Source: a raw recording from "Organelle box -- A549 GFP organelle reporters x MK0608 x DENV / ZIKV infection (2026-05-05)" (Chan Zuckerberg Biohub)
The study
Live human lung adenocarcinoma cells (A549), carrying one GFP organelle marker and one mCherry virus reporter per well, are imaged with or without dengue or Zika virus, and with MK-0608, an inhibitor of viral genome replication, or its solvent DMSO.

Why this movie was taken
It is one field of well G2, the uninfected, DMSO vehicle control, to set beside uninfected MK-0608 and Zika-infected DMSO wells. Fields of one well may overlap and are not independent replicates. Top left: GFP-tagged G3BP1, a stress-granule marker. Top right: label-free phase, one plane. Bottom left: mCherry pAL17, a Zika translocation sensor; from general knowledge, such sensors are anchored in the endoplasmic reticulum and enter the nucleus once cut by the viral protease. Bottom right: merge, GFP green, mCherry magenta. Spinning-disk confocal, 0.353 µm per pixel. Only four frames, at 0, 6, 12 and 18 h after the first, so cells can move, divide or detach unseen. GFP is a maximum projection that may not span the full cell depth. Fluorescence is reduced in size, with fixed contrast and gamma 0.7; bright parts can saturate. Bleaching, drift and focus are uncorrected.

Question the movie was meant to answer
Without virus or drug, how are G3BP1 and the sensor distributed, and do they or the cells change over 18 h?

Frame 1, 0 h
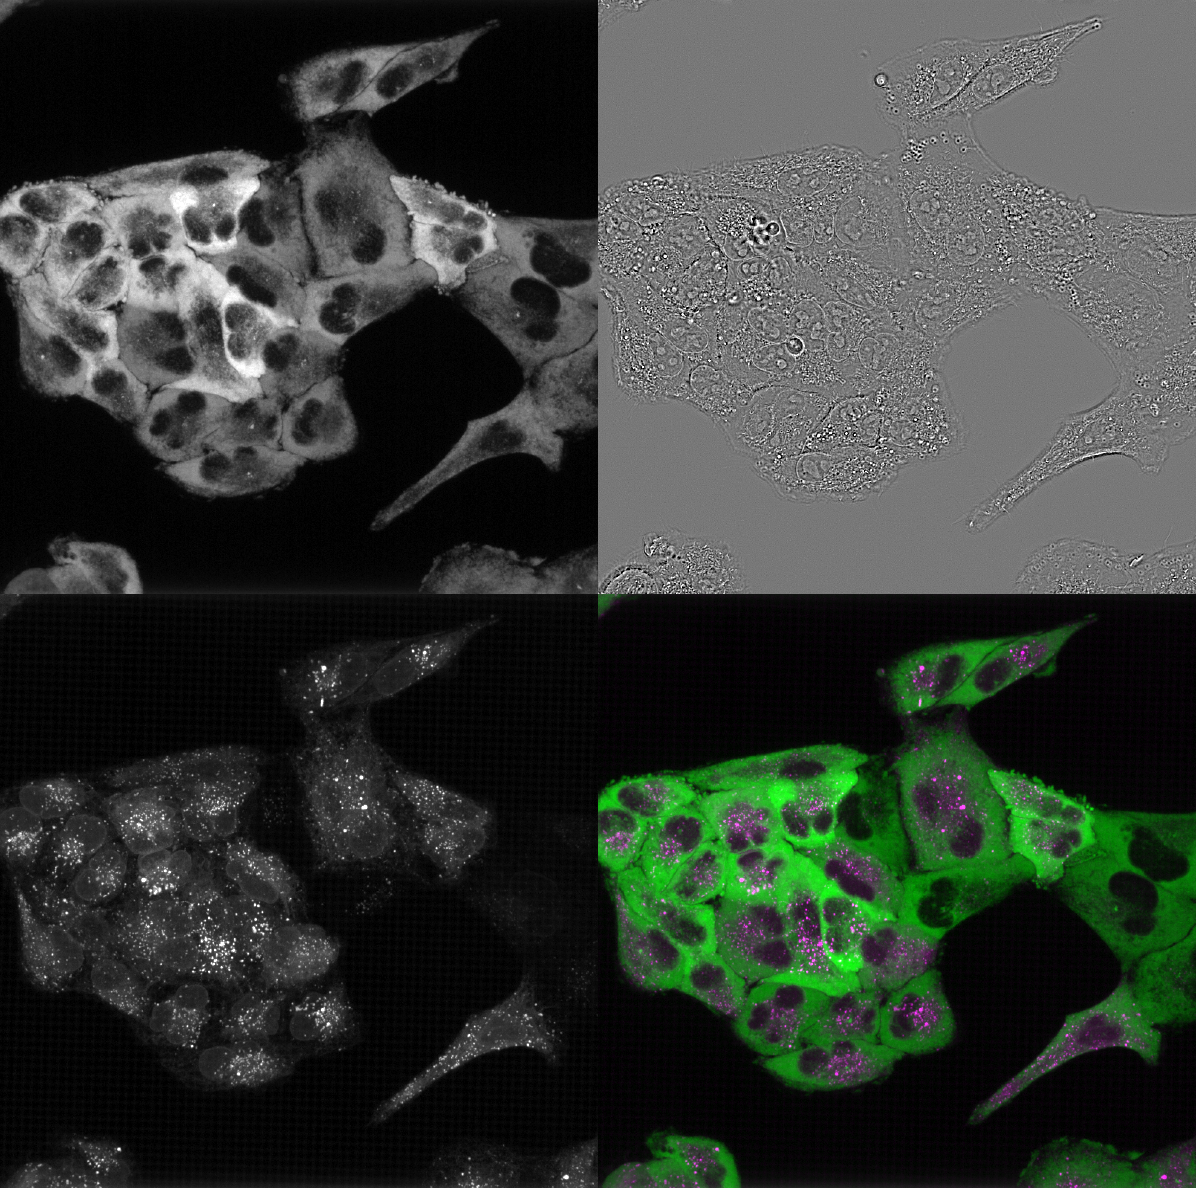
These A549 cells, an epithelial-like lung cancer line, are at rest: G3BP1 is dispersed and the Zika sensor has not accumulated in nuclei. G3BP1 is an RNA-binding protein that normally stays soluble in the cytoplasm. When stress stalls translation and releases mRNA from ribosomes, it condenses with that RNA into stress granules. Here it fills the cytoplasm smoothly and leaves the nuclei dark, with only a few faint specks and no field of large granules. Its level differs severalfold between neighbours, probably through uneven transgene expression.

The sensor forms a dim haze with faint nuclear rims, as expected for an ER-anchored protein, plus bright puncta clustered beside the nuclei. These puncta do not coincide with G3BP1 condensates; they may be lysosomes, where mCherry resists degradation, or sensor aggregates. A few cells on the right carry almost no sensor and could not report protease. Faint signal over some nuclei may come from ER above or below them.

The cells form a tight island with protruding margins and a spindle-shaped cell at its edge, and several have lobed or multiple nuclei. With no virus or drug, later frames test how far growth, crowding and imaging alone shift either reporter.

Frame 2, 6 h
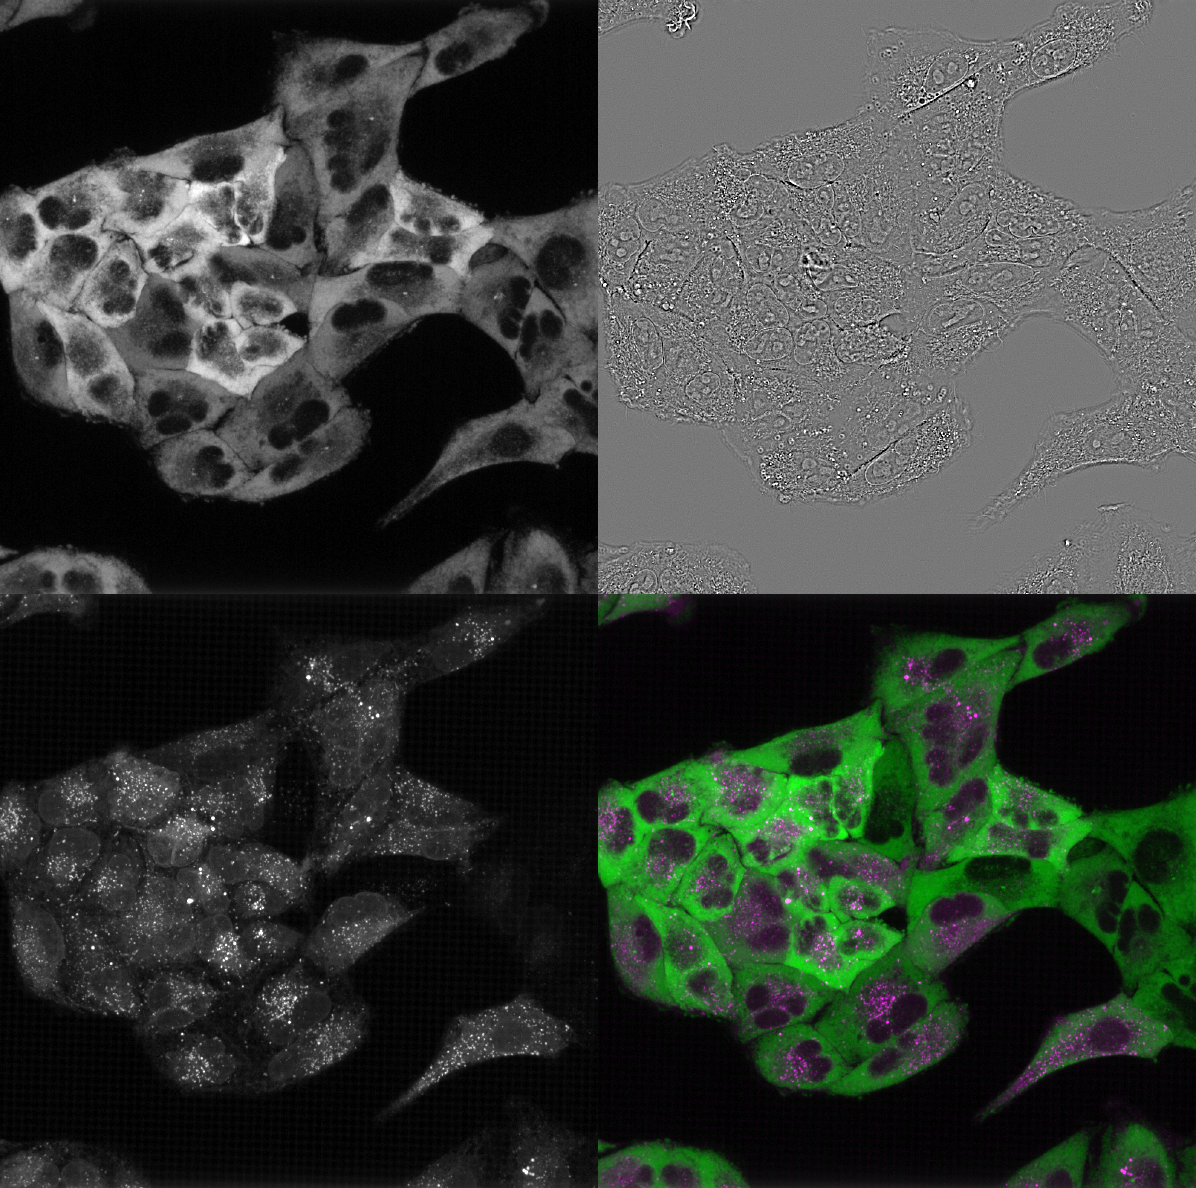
Over these 6 h the unstressed cells rearrange while G3BP1 stays dispersed. It still fills the cytoplasm and leaves nuclei dark, with only isolated specks, so stress-granule assembly is not evident. The sensor likewise remains in haze and puncta without a general nuclear build-up, as expected without viral protease. Sensor-poor cells persist, including one in the upper island and several on the right.

The cell that linked the island to the upper pair by a thin neck showed two large nuclei at 0 h. In its place now lie a cell with a chain of nuclear lobes, which fills and broadens the link, and a neighbour with one nucleus. The two match in G3BP1 and sensor level, and the surrounding cells are still accounted for, so an unseen, possibly abnormal division that shared the nuclei unequally is likely; overlap or arrival of a cell is the alternative. The spindle-shaped cell has widened but keeps its long tail. Inside the island a small gap has opened beside high-G3BP1 cells, probably where neighbours pulled apart.

Small high-G3BP1 cells now lie in pairs in the centre, where fewer, larger ones stood. They may be daughters, but mitosis was not seen and migration could also explain this. The brightest G3BP1 cells are somewhat dimmer, possibly from division, spreading or bleaching.

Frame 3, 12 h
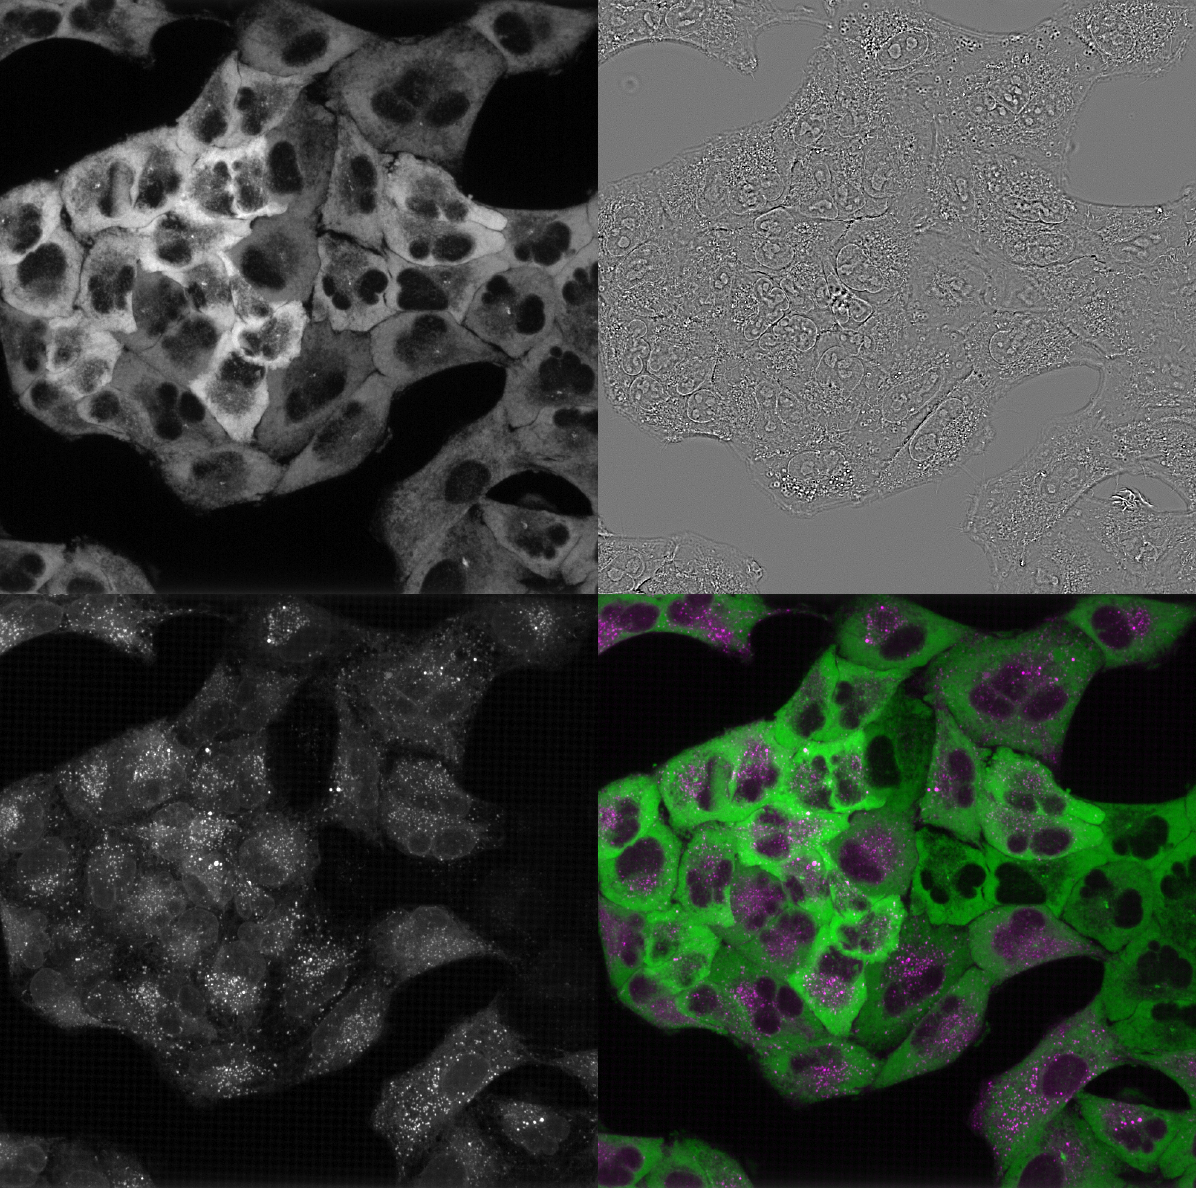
The island keeps spreading and growing without stress, and neither reporter has redistributed. Cells now cover about two thirds of the field, up from about half at 6 h, partly because new cells have come in along the upper left and lower right edges. G3BP1 remains smooth in the cytoplasm with isolated specks, so translation is probably not broadly stalled. The sensor stays in haze and perinuclear puncta with nuclei unfilled, even in crowded areas, which argues that crowding alone does not mimic protease cleavage.

The large multinucleate cell at the upper margin has flattened into free space, keeping its nuclei together; its weaker G3BP1 signal probably reflects thinning as well as low expression. The former spindle cell has lost its long tail and broadened against neighbours, consistent with rear detachment and renewed spreading. The small central gap has closed, so that separation was temporary.

At the upper left margin, two adjoining cells now occupy the place of one with a single large nucleus. Both share its even sensor haze and scarce puncta, and their G3BP1 levels match, which suggests daughters, though mitosis went unseen. The brightest G3BP1 cells hold their level over this interval, but the mean across the layer falls by about 7%; thinning, dilution by growth and slight bleaching all remain possible.

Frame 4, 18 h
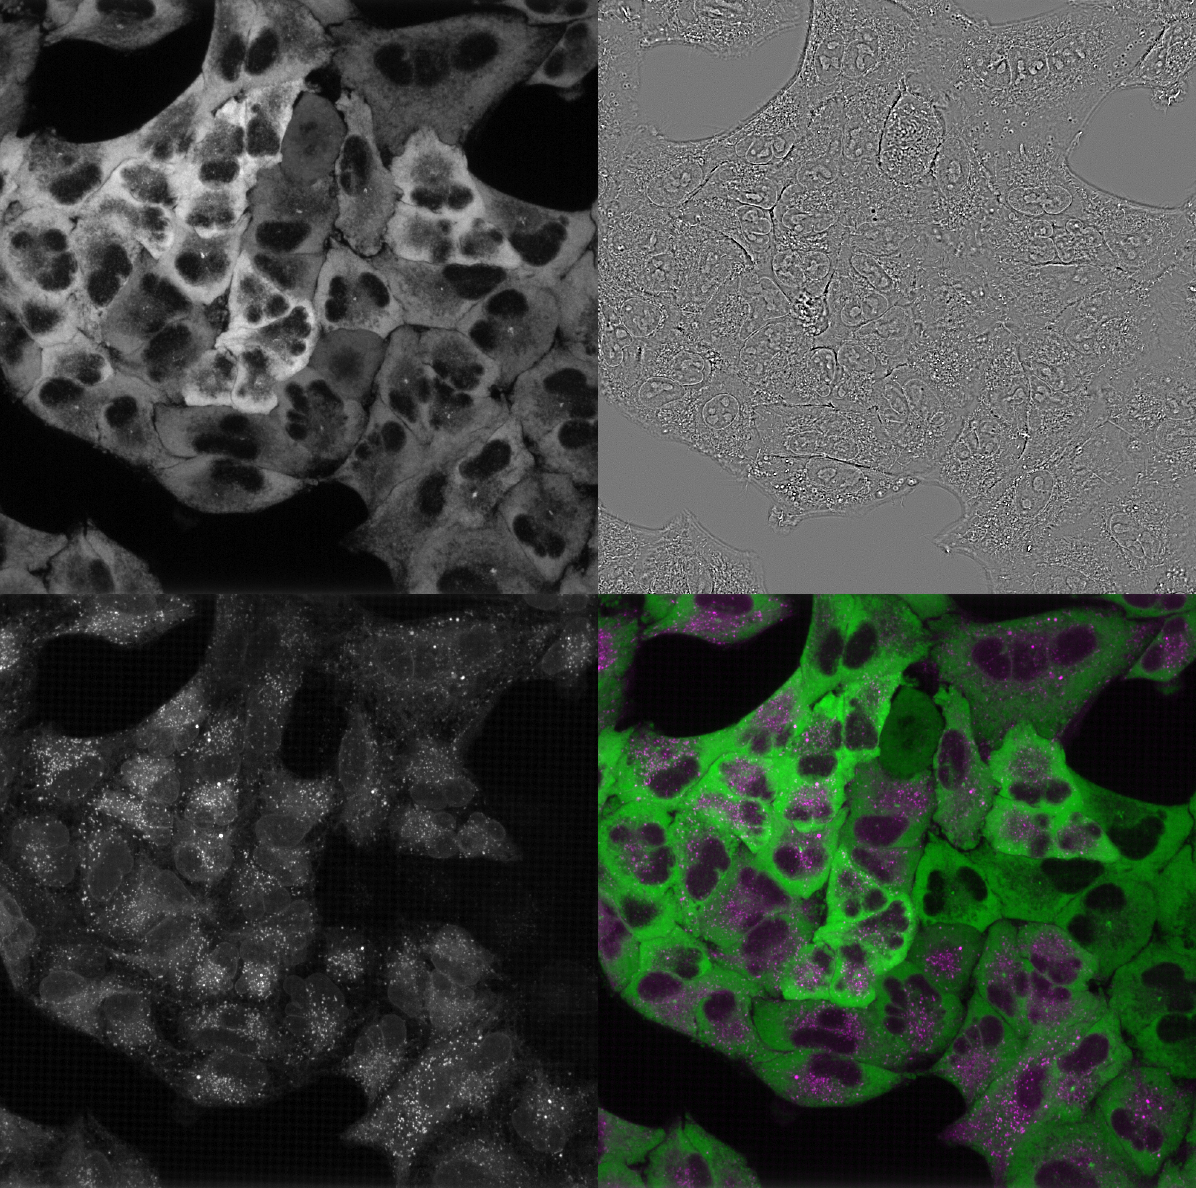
The unstressed layer keeps expanding and probably proliferating. A sensor-poor cell near the upper island, whose nucleus excluded G3BP1 at 12 h, has become oval with a sharp phase outline. G3BP1 now fills almost all of it except small dark patches. It has probably entered mitosis: nuclear-envelope breakdown would let cytoplasmic G3BP1 mix around condensed chromosomes. Early death with a leaky nucleus is the alternative. Another cell lower in the island also lacks a clear nuclear shadow but is less rounded, so its state is uncertain.

In the central high-G3BP1 cluster, the lowest cell of 12 h has given way to two side-by-side cells with matching G3BP1 and sensor clusters, while the cells above it appear to persist. A similar pair replaces the lower high-G3BP1 cell at the right of the island. Both look like daughters of unseen divisions. The island has joined the lower-right cells, filling the bay between them, and the multinucleate upper cell has stretched, spacing its nuclei in a row.

G3BP1 still shows only isolated specks, and the sensor has not accumulated in nuclei. The brightest sensor puncta are about a third fewer than at 12 h although the haze holds steady, so the punctate pool has faded through turnover, dilution or bleaching. Over 18 h, growth and crowding alone thus caused neither widespread stress-granule assembly nor evident sensor translocation.

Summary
Uninfected, drug-free A549 cells keep G3BP1 soluble in the cytoplasm and the Zika sensor outside the nuclei while their island spreads. At 0 h, G3BP1 is smooth and excluded from nuclei; the sensor forms haze, faint nuclear rims and perinuclear puncta. In general, stalled translation would condense G3BP1 with released mRNA, and viral protease would free the sensor to enter nuclei. Neither change becomes widespread here.

By 6 h, a binucleate cell linking the island to the upper cells has given way to a multinucleate cell and a mononucleate neighbour, and a small central gap has opened. By 12 h, that gap has closed, the spindle cell has lost its tail and the multinucleate cell has flattened. By 18 h, the island has joined the cells at lower right. Cell cover rises from 46% to 75% of the field. Three other fields of this well also fill in, so local influx alone is an unlikely cause; growth and spreading probably both contribute, though no division was resolved. One oval cell with G3BP1 throughout most of its interior is probably in mitosis; a sister field has a similar cell with a bar-like G3BP1-free zone, as a metaphase plate would leave.

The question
The movie answers largely, for this field. All four frames show dispersed, mostly cytoplasmic G3BP1 with isolated specks. The sensor's typical nuclear signal stays at 0.8–0.9 of its cytoplasmic surroundings throughout. The 18 h oval cell is an exception to G3BP1's nuclear exclusion, and a lower cell without a clear nuclear shadow may be another. The cells themselves do change, by spreading, rearrangement and probable division. Both reporters also dim modestly: mean G3BP1 over the layer falls by about a fifth, and the sensor loses its brightest puncta but not its haze.

The same readout does detect the expected responses elsewhere: in two Zika-infected DMSO fields, many nuclei fill with sensor by 12–18 h and many cells form bright G3BP1 granules. The control's stability is therefore not simply a blind assay.

Transient stress granules could have come and gone between frames. Sensor-poor cells could not report cleavage, and overlying ER makes weak nuclear signal hard to judge. The fields come from one well, so they are not independent replicates, and the inhibitor wells were not compared.

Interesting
1. Many cells have lobed or multiple nuclei. The large upper cell shows several from 6 h to 18 h, in the place of a cell with two at 0 h. An abnormal division or failed cytokinesis is possible; fusion or overlapping cells are alternatives. I am confident of the multinucleation, but not of its cause; some close nuclei may be lobes. Imaging every 5–10 min with DNA and membrane labels, alongside parental cells, would test it.

2. Sensor-poor cells retain G3BP1 and persist in groups, especially on the right. This may reflect inherited silencing or loss of the sensor transgene. Persistence is clear; clonality is a guess. Lineage tracking, sorting and regrowth, and transgene PCR could distinguish these.

3. Sensor puncta cluster near nuclei and fade: the brightest ones halve in number by 18 h although the cell area grows, while the haze stays level. All three sister fields do the same and image sharpness is steady, so the decline is real across this well and defocus is an unlikely cause. Puncta overlap G3BP1 specks no more than chance, so they are not stress granules. Lysosomes are a good candidate, since mCherry stays fluorescent there [PMC3931630]; a stable old pool could be diluted, cleared or bleached while new ER protein renews the haze. Confidence is high for the decline, low for its cause. LAMP1 co-imaging, lysosome inhibition and unilluminated controls would test this.

